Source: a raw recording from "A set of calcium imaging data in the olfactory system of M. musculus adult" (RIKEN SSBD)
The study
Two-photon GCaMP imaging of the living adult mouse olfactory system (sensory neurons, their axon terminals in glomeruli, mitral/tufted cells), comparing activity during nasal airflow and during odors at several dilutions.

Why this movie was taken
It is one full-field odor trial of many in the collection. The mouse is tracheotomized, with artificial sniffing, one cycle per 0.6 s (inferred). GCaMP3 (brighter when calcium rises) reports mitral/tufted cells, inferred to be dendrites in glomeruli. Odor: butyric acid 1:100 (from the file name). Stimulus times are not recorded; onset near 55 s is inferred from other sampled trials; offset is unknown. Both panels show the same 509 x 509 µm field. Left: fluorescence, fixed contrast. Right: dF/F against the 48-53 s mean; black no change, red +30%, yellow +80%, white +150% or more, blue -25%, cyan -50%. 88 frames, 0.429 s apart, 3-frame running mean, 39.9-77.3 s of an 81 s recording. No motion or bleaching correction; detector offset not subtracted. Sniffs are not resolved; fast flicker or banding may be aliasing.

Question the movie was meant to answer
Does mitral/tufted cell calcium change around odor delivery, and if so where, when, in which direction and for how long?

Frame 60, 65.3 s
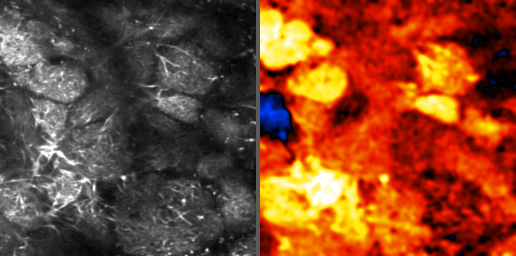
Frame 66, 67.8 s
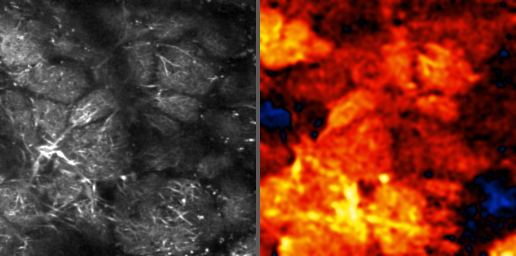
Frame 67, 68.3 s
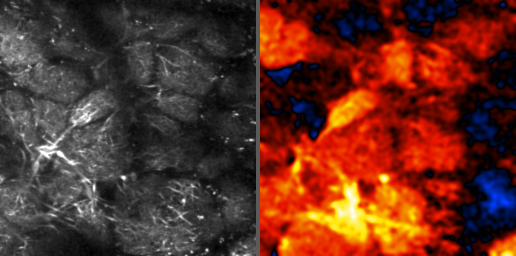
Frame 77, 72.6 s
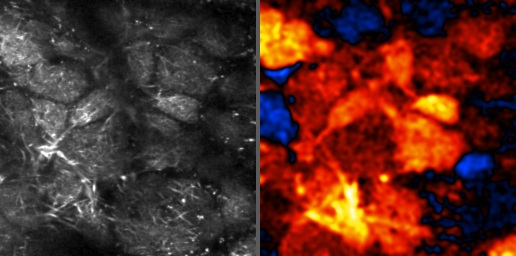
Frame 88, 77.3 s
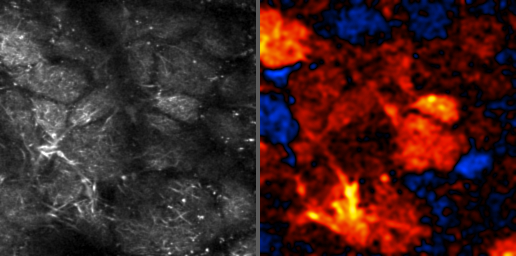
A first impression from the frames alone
Collapse, short pause and rebound too large for simple return to airflow-driven firing. Seen: the oval glomerulus goes from about +90% to +17% at 68.3 s and back to +80% at 69.6 s, and the corner tufts also regain calcium, while the upper-left oval, large upper-right and far lower-left glomeruli stay weak. Inference: the reference already contains airflow-driven activity, so merely resuming it should restore about 0%, not +80%. Something must be added: post-inhibitory after-discharge, potentiated airflow response, or residual odor driving only the most sensitive receptors after a pause at valve switching. The earlier notes did not use this baseline argument.

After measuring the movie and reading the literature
Some glomeruli dip then rebound after odor
At about 67-68 s, probably when the odor is switched off, some glomeruli lose most of their calcium signal within about a second, regain part of it a second or two later and fade over many seconds, in all three trials of the same odor; the regained signal still follows the artificial sniffs, but whether leftover odor causes it was not tested.

The tests that would identify the cause, a blank-valve trial, weaker dilutions and an odor or airflow trace at the nose, do not exist in this material. What follows is a firm observation and a provisional cause.

The event is real. In the main trial the oval glomerulus falls from +99% at 67.0 s to +16% at 68.3 s and returns to +86% at 69.6 s; the corner tufts go 111, 39, 77%. All three trials agree (rebound-map r 0.83-0.88). Segmentation gives 6 rebounding territories, of which 5 also dip in every trial; 8 others fall without rebounding. All are one field and one odor strength.

The first description needs correcting. The upper-left oval does rebound, weakly. The territory beneath barely collapses and mainly overshoots (21, 14, 60%). Three regions rise while the others fall, and the field mean does not rebound.

The reader argued that resumed airflow should restore only baseline. The sniff, too fast for the scan, appears as a folded 0.66-0.67 Hz ripple. After the dip it exceeds off-frequency controls in 17 of 18 rebounding territory-trials. It also does so in 10 of 24 trials of non-rebounding territories, at smaller amplitude. Before odor it does so in 4 of 18, all in the upper-left corner and left side, so the premise of airflow activity in the reference holds in places but not detectably in the oval. Since activity stays above the reference for seconds, something does seem to be added.

Sniff-locking disfavors a free-running after-discharge, but not one gated by sniffs. A gap of two or three sniffs would produce a dip of the size measured, and ripple phase cannot exclude a whole-sniff gap; such a gap does not explain the regions that rise or the later excess over baseline. Slow sampling and the running mean do not produce the dip: simulated steady sniffing never falls below 0.62 of its mean, whereas the oval falls to 0.16-0.36.

The simplest account of the excess is residual butyric acid at falling concentration, with lagging inhibition or a valve gap shaping the dip. Against it, the post-odor map matches the onset map no better than the sustained one. A potentiated clean-air response would look the same.

Source text and figure S4 were not accessible. Nearest opened work, under artificial inhalation, ascribes small transients just after odor to incomplete clearance; what remains new is the repeatable, glomerulus-specific dip and rebound. Glomeruli that prefer weaker odor are known, as are juxtaglomerular offset responses. Two afterimage papers are unread. I rate this a reproducible case of a known kind, probably partly a property of odor delivery.

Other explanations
1) Potentiated or disinhibited clean-air response, about 15%. For: it would be sniff-locked and exceed baseline; baseline ripple exceeds controls in 4 of 18 rebounding territory-trials, all in the upper-left corner and left side, so some airflow drive was present before odor there. Against: the oval has none (R2 <=0.09), although a dim right-hand glomerulus shows it in two of three trials (R2 0.56, 0.61) and loses it afterward. Not separable from residual odor without a blank trial.
2) A short valve or airflow gap with the sniff clock running, about 15%. For: simulation shows that two or three missed sniffs, after the 3-frame mean, take a signal to 0.05-0.54 or 0.01-0.30 of its level for indicator decays 0.3-1.0 s; the oval's dip is 0.16, 0.25 and 0.36. Phase cannot exclude a gap of whole sniffs. Against as sole cause: three regions rise during the gap, and a gap alone does not explain activity above baseline afterward.
3) Intrinsic after-discharge or post-inhibitory rebound, about 13%. For: opposite directions at once, seconds-long tail, odor afterimages described elsewhere (unread). Against a free-running form: sniff-locking in 17 of 18 territory-trials; the oval was excited during odor. A sniff-gated after-discharge is not excluded.
4) Motion, splice, averaging or display artefact, about 2%. Steady sniffing sampled this slowly and averaged gives minima of 0.62-0.88 of the mean in simulation, not 0.16-0.36; trials differ in sniff phase yet dip alike.

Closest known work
Nearest opened: PMC6597857 (passages read): artificial inhalation with two-photon imaging of mitral/tufted and other cells. Same: small transients right after odor, which the authors attribute to incomplete odorant clearance from in front of or inside the nasal cavity. Left as new: the reproducible, glomerulus-specific dip-then-rebound, with other glomeruli rising at the same time; not seen in the passages read. 
PMC11908152 (passages read): mitral/tufted glomeruli that rise then fall with concentration, most common in its model for high-affinity input, explained by interglomerular inhibition. Same: what the territory beneath would do if concentration falls. Differs: concentration series; no match for offset or rebound.
PMC3578271 (passages read): offset responses and rebound after inhibition in juxtaglomerular neurons. Differs: cell class, and no excited-dip-excited sequence in the passages read.
PMC8059884 (passages read): glutamate signals onto mitral/tufted dendrites that return slowly to baseline after offset. Differs: input signal.
PMC3610170 (passages read): apparent offset responses from sniff bursts in awake mice; here sniffing is imposed.
Unread: PMC3761593, Patterson 2013, odor afterimage (not openable) and Matsumoto 2009, persistent mitral discharge (reference only). These could reduce the novelty further.

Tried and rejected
Onset-map test for low concentration: not supportive. Whole-field pause: rejected as general, since three regions rise during it. Sniff aliasing plus running mean as the source of the dip: rejected by simulation. Sniff-clock reset: the phase differences between windows are often near -0.4 to -0.9 rad, but range from -1.2 to +1.1 among regions that retain ripple; odor and post windows also fit frequencies 0.010-0.015 Hz apart. My first report called this 'no reset'; it only shows no obvious reset. Spill from the territory beneath into the oval: unlikely, the oval is higher (98 vs about 57%). Weaker-dilution and blank trials: not available.

